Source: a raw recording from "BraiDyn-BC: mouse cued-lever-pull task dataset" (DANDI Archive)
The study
25 water-restricted, head-fixed mice learned over 15 sessions to pull a lever with the right forelimb within 1 s of a tone and hold it for water. The collection was made to relate cortex-wide activity to movement and to behavioural change during learning.

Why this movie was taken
It is one excerpt of many, not chosen for its content: female VG1-GC#119 (VGluT1-Cre::Ai162, 164 days), awake, training day 7 (57 of 165 trials rewarded). GCaMP6s in excitatory neurons reports population calcium, through intact skull. Olfactory bulbs top, visual cortex bottom, left hemisphere left. Left panel: blue-excited fluorescence, fixed contrast. Right: blue minus violet dF/F (brighter = more active; some vessel signal may remain), against each pixel's 25th percentile in this clip, -4.2 to +33.5%. Nine raw frames averaged, about 0.3 s per frame, 0-59.4 s; faster changes are blurred. No scale. Tones: missed 3.9, 17.4, 22.6, 31.9, 36.6 s; pull too short 13.0, 42.1, 51.7 s; successful 56.5 s (water 56.7 s). Main pulls: 8.0-9.1, 13.7, 19.0, 24.2-28.0 (several brief), 37.7, 42.4, 43.9, 46.9, 52.1, 56.6-58.4 s; licking accompanies most. Load-sensor movement is highest at 26-28 s.

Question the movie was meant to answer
Does activity across dorsal cortex change around tones, pulls, licks, water or other movement, and where and when?

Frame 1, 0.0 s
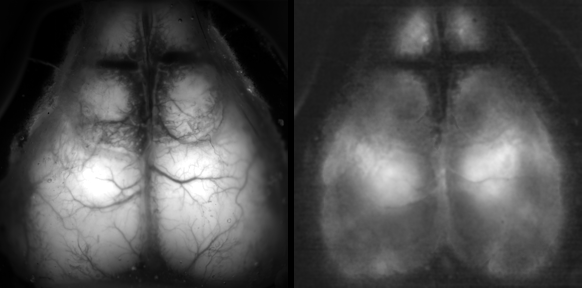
This is the dorsal cortex of an awake mouse, with the olfactory bulbs in front, motor areas behind them, somatosensory areas at mid-length and to the sides, and retrosplenial and visual cortex at the back. Excitatory VGluT1 neurons carry GCaMP6s, so each cortical pixel pools calcium from many cell bodies and much neuropil, weighted toward upper layers. These neurons exchange signals through thalamic loops, local connections and the corpus callosum, which helps matched areas of the two hemispheres act together. The experiment asks how this network changes around tones, right-forelimb pulls, licks and water in a mouse still learning, which might favour left sensorimotor cortex or recruit both sides.

The clip opens during an action, not at rest: the lever is recorded as pulled at 0.0 s and the lick sensor is touched until 0.2 s, with no tone listed. Excitatory populations are far above their low-activity reference (about 27%) in a matched pair of patches, probably limb and trunk somatosensory cortex, extending forward and outward. Frontal motor, medial retrosplenial and most visual cortex is moderately active, at 7-10%, so the sensorimotor areas lead a wider rise. Such symmetry despite a right-forelimb task suits posture, licking and body movement on both sides. Both olfactory bulbs are also raised, perhaps through sniffing. The raw fluorescence mainly shows expression, illumination and vessels, and residual blood signal may contribute along the midline.

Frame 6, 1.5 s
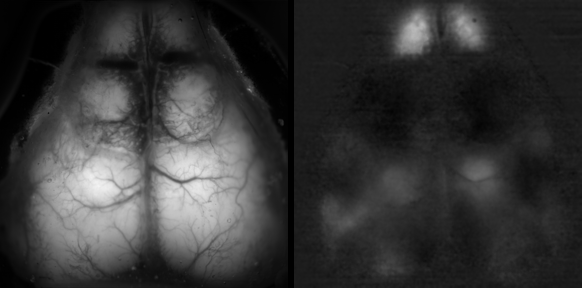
Excitatory activity is subsiding across most of dorsal cortex, in both hemispheres together, after the pull and licks that were under way as the clip opened; the last lick contact is at 0.2 s. The limb and trunk somatosensory patches fade from about 27% to 5% over 1.5 s and shrink from their front and outer edges, leaving a compact core, crisper on the right. Frontal motor cortex drops from moderate activity to slightly below its reference, the first area to get there.

The fall is not uniform. By 0.6-0.9 s a band running from the somatosensory patch toward posterolateral cortex stands out, most clearly on the left, where it rises slightly while other areas fall and outlasts frontal activity. The olfactory bulbs keep rising to 1.2 s, which argues against a simple change in illumination.

Probably the action has ended and the thalamic, callosal and feedback drive it recruited is being withdrawn from both sides. GCaMP6s releases calcium slowly, so spiking may have dropped earlier and faster than this fade. The bulbs may be driven by sniffing or odour input that follows the action.

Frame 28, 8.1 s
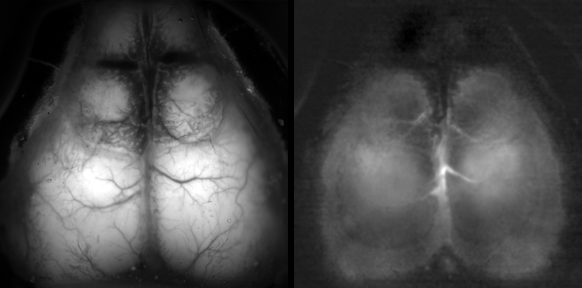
Dorsal cortex moves from quiet into a broad, bilateral surge at the uncued 8.0 s pull, and frontolateral motor cortex leads it. After the missed tone at 3.9 s no area shows a strong response: at 4.2-4.8 s frontolateral and lateral areas dip 3-4% below reference while retrosplenial cortex is only faintly raised, within the range of ongoing fluctuation.

At 6.9 s visual areas rise weakly, more on the right, and fade. Frontolateral motor cortex then climbs to 8-9% on both sides at 7.5 s with limb cortex still near reference, about 0.5 s before the pull and just before the first lick at 7.9 s. That suits preparation of licking or pulling, although small unlisted movements could do the same. By 8.1 s excitatory calcium is high almost everywhere, strongest in limb somatosensory cortex and nearby sensorimotor areas, and raw fluorescence rises too. Similar strength on both sides, despite a right-forelimb pull, suggests whole-body effort, licking and arousal add to limb commands and touch or proprioceptive feedback.

The bulbs do not lead: they have been at or below reference since about 5 s, the left further, and only start to climb with the surge. The midline sinus and its veins brighten more than the cortex without a sideways shift of the brain, probably a blood-volume change or movement toward or away from focus, so midline retrosplenial activity is uncertain.

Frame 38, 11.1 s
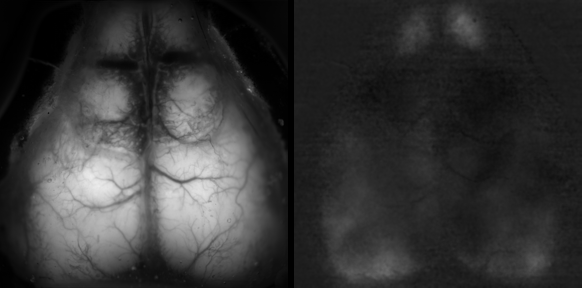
Excitatory activity peaks in limb and neighbouring sensorimotor cortex while the lever is still being pulled (8.7-9.0 s), then collapses within about 2 s of its end at 9.1 s, which is also when licking stops. The peak is bilateral and, if anything, brighter on the right, the same side as the working forelimb, which again favours whole-body movement and arousal over a purely contralateral command.

The decline has an order. Frontal motor and central limb areas drop first, to half by 10.5 s; left posterolateral somatosensory cortex instead climbs to a late peak near 10.2 s and visual cortex to one near 10.5 s, again strongest on the left. By 11.1 s frontal cortex is at or below reference and only weak posterior activity remains. The posterolateral site lies close to where right-whisker stimulation first raised this mouse's left cortex under anaesthesia, so whisker areas are a fair guess.

The olfactory bulbs join late: they climb from below reference through 8.4-8.7 s, peak near 10.2-10.5 s and then fade. Sniffing and whisking after an unrewarded pull could explain both the bulbs and the posterolateral signal, but neither is measured here. The midline sinus and veins turn from bright to dark while cortex is still active, which separates their signal from the calcium peak.

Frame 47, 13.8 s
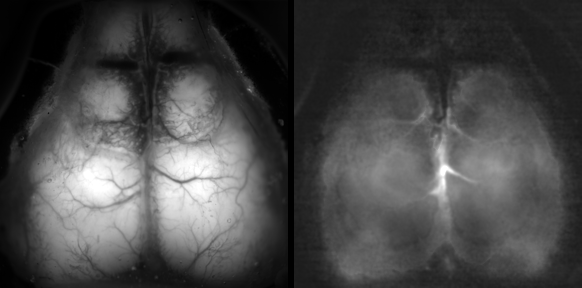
Excitatory populations stay quiet for about 2 s, then surge in both hemispheres around the next pull. Limb and trunk somatosensory cortex falls to or below reference from 11.4 to 13.2 s, deepest on the right, and that same right territory is among the strongest at 13.8 s. Low sensory feedback during a still period could explain the trough. Medial frontal cortex rises faintly at 12.0 s but fades without a listed pull. Both olfactory bulbs sink below reference, left first, then recover at 13.8 s.

The tone sounds at 13.0 s, yet 13.2 s shows no clear response; auditory cortex lies at or beyond the lateral edge. The surge starts in the 13.5 s frame, whose 0.3 s includes the first lick at 13.6 s and the pull at 13.7 s, and roughly doubles by 13.8 s. No frontal rise precedes it here, so this onset looks movement-linked, though 0.3 s blur cannot separate a late command from movement and feedback. The sinus and veins brighten within the same two frames, rather fast for activity-driven blood flow, and the brain does not shift sideways, so effort-related venous change is the likelier cause, perhaps adding to the diffuse rise too.

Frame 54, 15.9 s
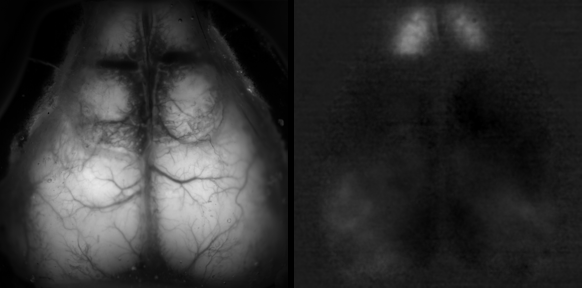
Excitatory populations in limb and trunk somatosensory cortex peak on both sides at 14.1-14.4 s, then fall to near or below reference by 15.9 s. The midline sinus and veins lose most of their brightness by 14.4 s while the cortical patches remain strong, so vascular signal cannot explain the whole surge. A brief failed pull, with licking until 14.3 s, probably engages posture, mouth and touch feedback bilaterally, and slow GCaMP6s decay prolongs the response.

The sequence of the 8.0 s pull repeats: frontal motor cortex dims first, limb areas next, and posterolateral bands linger to 15.6 s, this time about equally on both sides. The bands cross the posterolateral site that right-whisker stimulation first raised in this mouse under anaesthesia, so a whisker contribution stays possible; the darker lateral hollow in front of the left band is a neighbouring area that is simply less engaged. Right frontal and limb cortex ends lowest.

Both olfactory bulbs climb from 13.8 s, peak near 15.3 s and stay high as cortex quiets. This second lag after an unrewarded pull suggests water is not needed; renewed sniffing is plausible but unmeasured.

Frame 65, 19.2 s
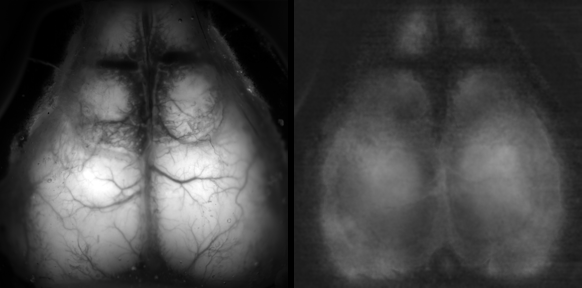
Excitatory populations show a small frontal rise after the missed tone, fall back, and then surge across both hemispheres with the next pull. Before the tone, activity is already shifting: at 16.5 s weak frontal and limb bands accompany a posteromedial trough, deepest on the right, and by 17.1 s small lateral somatosensory patches appear, clearer on the left. From 17.7 s, about 0.3 s after the tone, frontal motor cortex brightens bilaterally, reaching 7-8% at 18.0 s, more on the right, with lateral somatosensory cortex. It mostly fades by 18.6 s, without a main pull or lick. This could be an alerting response, an abandoned action or small orofacial movements, but similar, weaker frontal activity preceded the tone, so one trial cannot decide.

By 19.2 s, just after the 19.0 s pull and its licks began, limb and trunk cortex is again strongest on both sides, at about 15%. The sinus and veins reach only about 10%, well below the limb areas and weaker than at the two earlier pulls, so vascular signal can explain less of this rise. The bulbs, below reference from 17.1 to 18.3 s, now rise with the cortex, so their lag after earlier pulls is not fixed.

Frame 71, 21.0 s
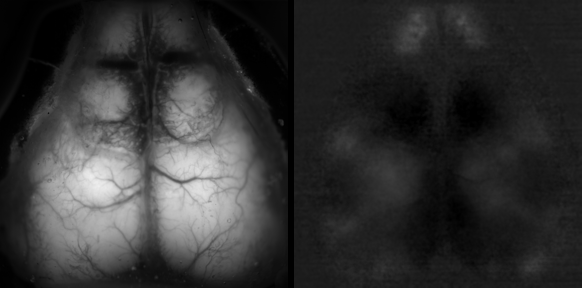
Excitatory populations in limb and trunk somatosensory cortex peak at 19.5-19.8 s, then quieten within about 1.2 s, repeating the response to earlier pulls. A compact forward-lateral focus on the right, probably near forelimb cortex, is at least as bright as the left patch. This is ipsilateral to the working limb, so bilateral posture, bracing or licking still fits better than a purely contralateral command. The cortex brightens as the sinus and veins darken, so most of this peak cannot be the vascular brightening seen at 19.2 s.

Frontal motor cortex drops sharply by 20.4 s while limb cortex and posterolateral bands persist on both sides. By 21.0 s medial frontal cortex is below reference in a symmetric pair of troughs. Withdrawn drive, local inhibition or residual blood-volume change could contribute.

The olfactory bulbs dip at 19.5-19.8 s, then rise again from 20.1 s and outlast the cortex. A late bulb rise thus recurs alongside the early one, qualifying my last note.

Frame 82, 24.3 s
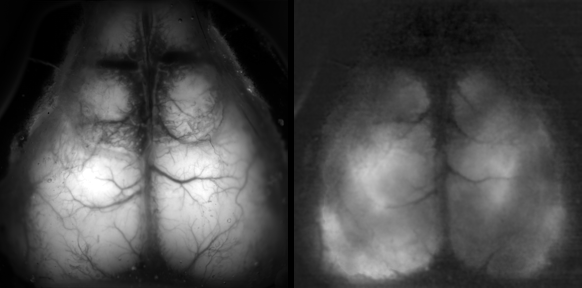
Excitatory activity moves from a weak medial pattern to a strong bilateral surge as the pulls starting at 24.2 s begin. From 21.6 to 22.2 s retrosplenial and medial cortex rises on both sides while lateral and posterolateral areas dip, perhaps a spontaneous shift during a quieter period. Frontal motor cortex is already up at 22.2 s, before the tone at 22.6 s. By 22.8 s it is joined by lateral somatosensory cortex, as after the previous tone, but both mostly fade by 23.1 s. The repeat is suggestive, but the early frontal rise again prevents calling it tone-evoked.

At 24.0-24.3 s limb and trunk cortex surges on both sides, slightly stronger on the left. The striking difference lies further back: left visual and posterolateral cortex jumps to about 20% while the right visual area stays near 6%. A one-sided change outside forelimb cortex does not follow from a contralateral limb command; unequal visual or whisker input, or independent local drive, fits better. No lick is recorded until 25.2 s, so this surge does not need licking. Sinus and veins stay dark, so the vascular brightening at earlier pull onsets is not obligatory. The bulbs, deeply below reference at 23.1-24.0 s, only partly recover.

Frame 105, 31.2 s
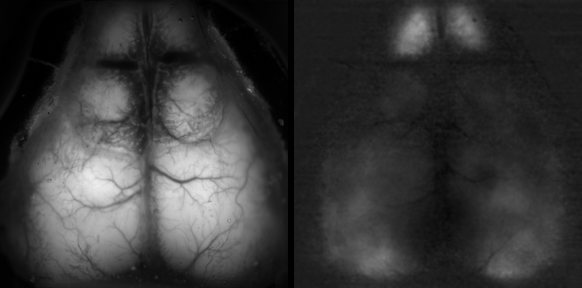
Excitatory populations stay strongly active on both sides through the repeated pulls, for about 5 s rather than the 1-2 s seen after brief ones. Repeated motor commands and touch or proprioceptive feedback probably renew calcium before GCaMP6s can decay.

The active territory shifts within the bout. Limb and trunk cortex dominates at 25.5 s; left visual cortex exceeds the right by 10-16% from 24.3 to 26.7 s, the largest hemispheric difference so far, and left posterolateral cortex stands out with it. At 27.9-28.2 s, during peak body movement and the last pull with its licks, forward-lateral sensorimotor cortex reaches 27-33% on both sides, its highest so far, perhaps through forelimb and orofacial engagement. Retrosplenial cortex stays comparatively low.

Activity falls by 29.7 s, about 1 s after licking stops at 28.6 s, then rises again to 14-16% in limb cortex at 30.3 s. Licks at 29.9-30.3 s are recorded but no pull, so licking, or body movement that goes with it, can recruit bilateral sensorimotor cortex without the lever. By 31.2 s that has gone and visual patches remain.

The bulbs rise by 26.7 s, dip at 27.6-28.2 s and stay strong from 28.8 s, so they fluctuate during movement as well as following it.

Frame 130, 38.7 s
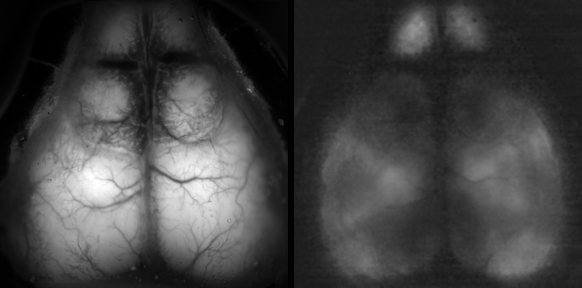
Excitatory activity falls into a quieter state, rises without a listed tone or pull, then rises again around the next pull. A small limb rise at 31.5-31.8 s accompanies a single lick contact and is already fading after the missed tone at 31.9 s; by 32.4 s medial frontal and lateral somatosensory cortex is below reference on both sides.

At 34.2-34.8 s limb, trunk and posterolateral areas are broadly active while the sinus stays dark. No lick or pull is recorded, but load-sensor movement returns to near its average in this window, so unlisted body movement is the likeliest cause. As this fades, frontolateral motor cortex rises alone to about 11% on both sides at 35.7 s, extending to lateral cortex by 36.0 s and largely gone by 36.6 s. It precedes the 36.6 s tone by 0.9 s and the pull by 2 s, so it is not tone-evoked; internal drive, an abandoned action or small movements fit better. The left visual patch stays at 10-12% from 31 to 35 s, outlasting the right.

From 37.5 s, as licking and the 37.7 s pull begin, limb and lateral sensorimotor cortex rises, and sinus and veins flash at 37.8 s; limb cortex peaks at 38.1-38.4 s as the vessels darken, supporting a neural response. The bulbs, near reference at 37.2-37.5 s, then climb strongly.

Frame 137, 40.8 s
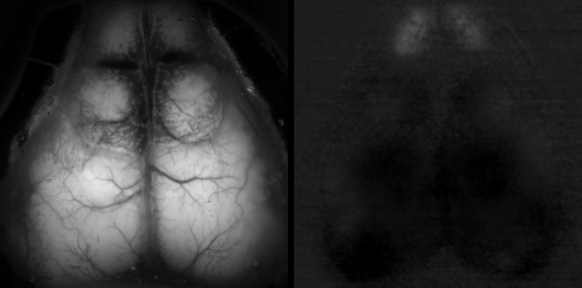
Excitatory activity drains from both hemispheres within about 1.5 s of the end of the pull and licking at 38.2 s, and quiet spreads from front to back. Frontal motor cortex dips below reference in a symmetric pair of troughs at 39.6-39.9 s, while limb, posterolateral and visual areas are still fading. By 40.5-40.8 s the frontal troughs have partly recovered and the deepest ones lie over limb and trunk cortex, the same territory that was strongly active at 38.7 s. Earlier loss of motor drive, followed by loss of touch and proprioceptive feedback, could produce this order. Local inhibition may deepen the troughs, as may a delayed blood-volume rise not fully removed by the violet correction.

Posterior visual cortex fades last, but this time the right patch persists to 40.5 s as the left falls below reference. The left-sided persistence in earlier notes is therefore not a fixed asymmetry.

The olfactory bulbs stay strong through 39.6 s, drop by 40.2 s, yet remain above reference as cortex quietens, again separating their drive from cortical activity.

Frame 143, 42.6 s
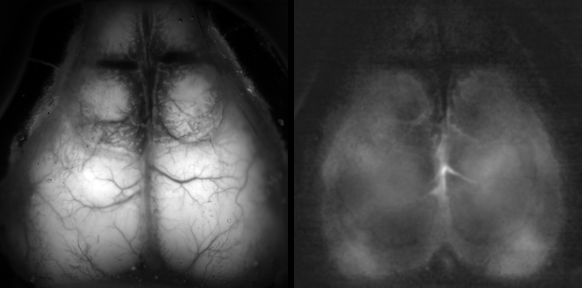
Excitatory populations move from quiet through small, shifting regional rises into a broad bilateral surge around the pull at 42.4 s. Before the tone, faint limb and retrosplenial activity at 41.4 s flanks deep lateral and posterior troughs. By 41.7 s, medial frontal and posterolateral visual patches brighten slightly on both sides, more on the right; the frontal activity, at most 4%, largely fades by 42.0 s. This again places frontal activity ahead of a tone, but it is so weak that spontaneous dynamics fit as well as preparation, small movements or alerting.

In the 42.3 s frame, which spans the start of the pull and licking at 42.4 s, the sinus and veins brighten sharply while cortex rises only modestly and the brain does not shift sideways. That favours effort-related venous change over blood flow driven by that activity. By 42.6 s limb cortex is strongest, especially on the right, and right visual cortex is close behind, more prominent than at most earlier onsets. Visual patches preceded the tone, so an ongoing visual or arousal-related state probably merges with movement signals.

The bulbs, still raised at 41.4 s, drop by 41.7 s, before the pull, completing their decline from the previous bout, perhaps as sniffing wanes.

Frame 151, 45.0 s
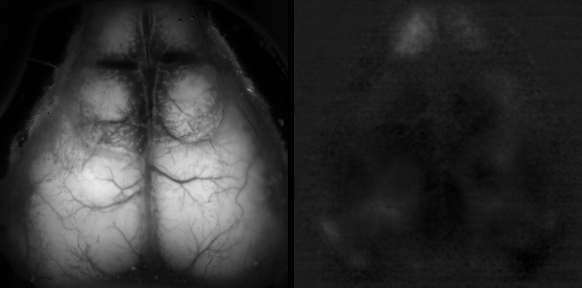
Excitatory populations in limb and neighbouring sensorimotor cortex strengthen on both sides after the 42.4 s pull, then lose nearly all their activity by 45.0 s. The sinus and veins fade from about 20% to 6% by 43.2 s as a right focus, probably near forelimb cortex, rises to about 20% and holds through 43.5 s, so vascular change cannot explain this peak.

The 43.9 s pull brings no second surge: at 44.1 s limb and posterolateral areas remain active but are declining, and frontal cortex falls fastest. No lick is recorded with this brief pull, unlike most others, so a lever movement alone need not raise cortical activity. It may have involved little body effort, or its response may be hidden within the earlier decay. Most activity vanishes by 44.7 s, leaving paired frontal troughs. That is quick for a slow sensor, so residual blood-volume change may deepen it.

Both bulbs start rising at 42.9 s, peak near 43.8-44.1 s and outlast the cortex, the left more strongly. This again fits sniffing after an unrewarded pull, though breathing is unmeasured.

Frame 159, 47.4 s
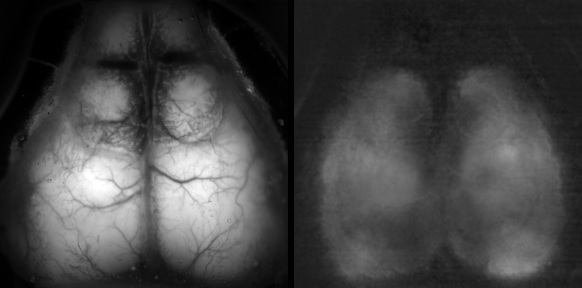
Excitatory activity builds from front to back before an uncued pull, the clearest such sequence so far. At 45.9 s limb and trunk cortex sinks far below reference on both sides, deepest on the right, perhaps through low sensory feedback, local inhibition or residual blood signal. By 46.2 s, about 0.7 s before the 46.9 s pull, frontolateral motor cortex brightens bilaterally while the limb troughs persist and vessels stay dark. This lead exceeds the frame blur and suits preparation of pulling or licking, although small unlisted movements remain possible and similar frontal rises occurred without pulls.

Activity extends backward by 46.5 s as the limb troughs fill, with posterior visual patches strengthening alongside. At 47.1 s the hemispheres surge as sinus and veins brighten; by 47.4 s the vessels fade, yet left limb cortex, a right forelimb-region focus and right visual cortex remain strong, favouring neural activity there. The bulbs fall below reference by 46.2 s, again before the pull, perhaps as sniffing changes.

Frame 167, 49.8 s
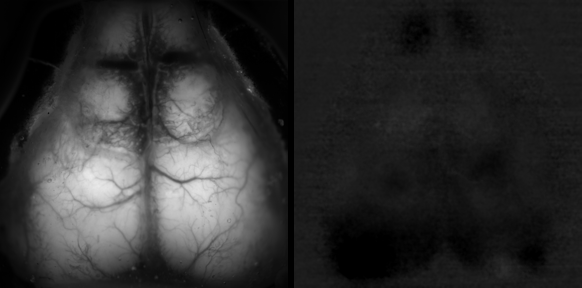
Excitatory activity peaks across limb, sensorimotor and visual cortex at 47.7-48.0 s, as pulling and licking end, then drains from both hemispheres in under 2 s. Frontal motor cortex again falls first, reaching paired troughs by 48.6-48.9 s. The right limb region then fades ahead of the left, which keeps a small core at 48.9 s. Motor drive probably ends before touch and postural feedback, with slow GCaMP6s decay adding a tail.

Visual areas separate by hemisphere during this fall: at 48.6 s the right posterior patch still holds about 15% while the left is at 4%. The right then fades, last visible at 49.5 s, and the left becomes a deep, broad trough by 49.8 s. Callosal coupling therefore does not force matched activity. Unequal visual input or local inhibition could contribute, as could residual blood signal to the trough, although it does not follow visible vessels. Small limb troughs, first on the right, accompany it as the frontal ones refill.

The olfactory bulbs rise from 47.7 s and are strong at 48.3-48.6 s, again late after an unrewarded pull. This time they do not clearly outlast the cortex, sinking below reference by 49.8 s.

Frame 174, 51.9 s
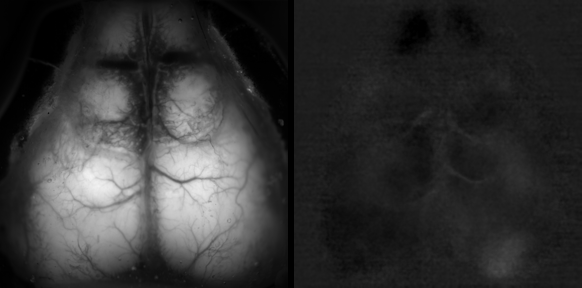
Excitatory populations again sink in limb cortex before a pull, this time before the tone as well, but the frontal rise that accompanies it is faint. The left visual trough refills by 50.4 s. By 51.0 s limb, trunk and lateral somatosensory cortex falls far below reference on both sides, while posterior visual cortex rises, more on the right. Such opposed changes argue against a global loss of arousal; low body feedback or local inhibition could quiet the limb areas, with residual blood signal possibly contributing. In other mice, widefield calcium also falls in the seconds before self-initiated lever pulls (PMC9671502).

At 51.3 s frontolateral motor cortex brightens on both sides, ahead of the 51.7 s tone and 52.1 s pull, but reaches only about 3%, against 11-13% before the uncued 46.9 s pull. The timing matches that earlier lead, yet so small a rise is weak support for preparation. Limb troughs largely fill by 51.6 s, but no broad surge follows the tone by 51.9 s; sinus and veins brighten slightly. The right visual patch persists as left posterolateral cortex dips again.

The bulbs recover by 50.4 s, then fall again from 51.6 s, the left further, possibly as sniffing changes.

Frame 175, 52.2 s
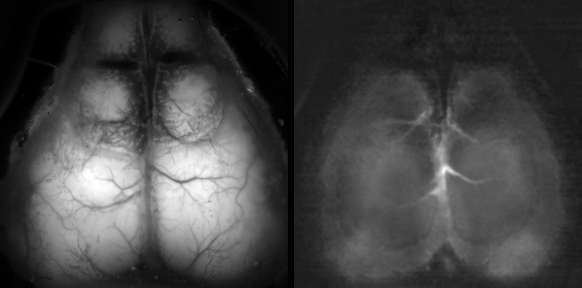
Excitatory populations rise across both hemispheres within one 0.3 s frame as the short pull begins at 52.1 s. Cortex was still near reference at 51.9 s, 0.2 s after the tone, so the surge follows the pull more closely than the tone, although a delayed tone response cannot be excluded.

The midline sinus and its veins brighten far more than the cortex, as at 42.3 s. Venous change from bracing probably adds to the diffuse rise, so its true neural size is uncertain; the brain itself shows no sideways shift. Broad limb and lateral sensorimotor areas rise to about 10% and fairly evenly on both sides, while medial frontal cortex stays dimmer at 4-5%.

Posterolateral visual cortex rises just as much and stands out as a separate patch away from the large vessels. The left side climbs from a trough to nearly match the right patch, which was already active, so movement or arousal probably recruits both sides despite their earlier mismatch. The bulbs return from a trough to about reference, perhaps through renewed sniffing.

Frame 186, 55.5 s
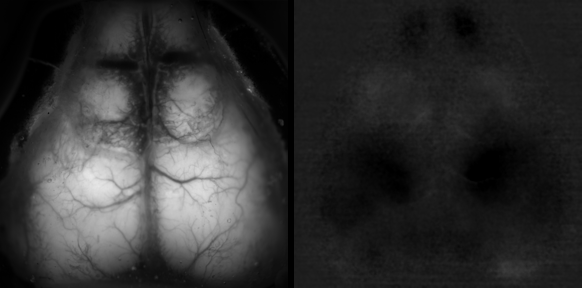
Excitatory populations in limb, lateral sensorimotor and visual cortex strengthen on both sides by 52.8 s, then fall into a deep limb-area trough by 55.5 s. The sinus and veins are already dark at 52.8 s, so vascular brightening cannot explain this peak.

Frontal cortex again fades first, reaching paired troughs by 54.0 s, while visual patches last to 54.3 s and a small right one remains. As frontal cortex refills at 54.9 s, limb troughs emerge, first on the right, then on both sides. This repeated order suits motor drive ending before body feedback. However, the right trough starts along a large vein, about 2-3 s after the pull, so delayed blood-volume change probably contributes.

Faint frontolateral activity beside these troughs at 55.5 s resembles the states before the two previous main pulls, so preparation is possible.

The bulbs peak near 53.4 s, left more strongly, but sink below reference by 55.5 s, perhaps as sniffing wanes.

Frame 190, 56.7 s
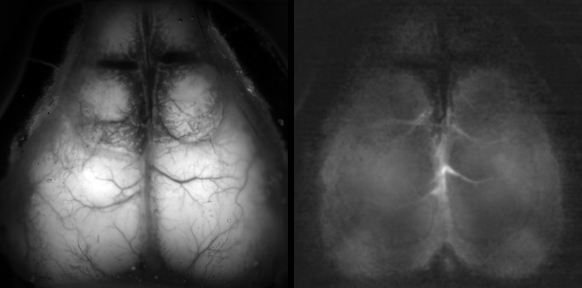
Excitatory populations again rise in frontal cortex before a pull, this time also before the tone at 56.5 s. At 55.8 s frontolateral motor cortex brightens to about 6% on both sides while limb troughs are at their deepest. This precedes the 56.6 s pull by about 0.8 s, a lead like those before the two previous main pulls, and lies between them in size. The pull follows the tone by only about 0.1 s, very fast for a cued reaction, so the mouse was probably already preparing to pull or making small movements, and the tone may have coincided.

Retrosplenial cortex joins in paired bands flanking a still-dark sinus, which favours neural activity there, perhaps arousal or internal-state signals. The bands strengthen from 4% to about 8% by 56.4 s as frontal activity fades and limb troughs fill, the right one last, so activity spreads from medial cortex before limb areas join.

At 56.7 s both hemispheres rise in limb, lateral and visual areas as sinus and veins brighten sharply, so part may be vascular; water is too recent to credit. The bulbs, deeply low until 56.4 s, return to about reference.

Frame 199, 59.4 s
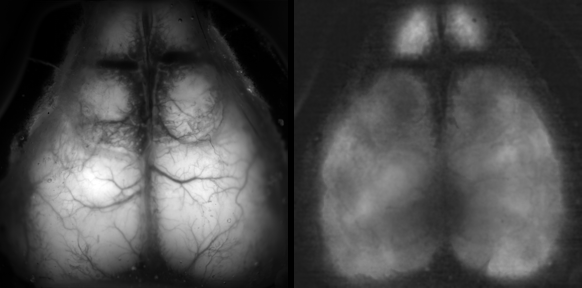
Excitatory populations in limb and lateral sensorimotor cortex stay active on both sides through the successful 56.6-58.4 s pull and keep climbing, reaching their peak of about 22% at 58.8 s, after lever and lick contacts have ended (58.4 and 58.3 s). The sinus and veins brighten again at 57.6-57.9 s but are dark by 58.2 s while the left limb core and a right focus, probably near forelimb cortex, remain bright, favouring neural activity. Holding, licking and touch feedback could maintain it during the pull. The later climb falls in a period of high body movement on the load sensor, so posture or lever release may drive it; with one rewarded trial, water cannot be separated from the longer pull.

Medial frontal cortex stays much dimmer than its surroundings during the pull, then partly fills from 58.5 s. By 59.4 s limb activity has dropped, yet lateral and frontolateral cortex remain raised, without the earlier front-first collapse. Continued movement is plausible; swallowing is possible, but no licking is recorded. Retrosplenial cortex has dimmed, while the right visual patch again outshines the left.

Both bulbs rise from 58.5 s, strongly by 59.4 s. The late rise therefore also follows reward, perhaps through sniffing.

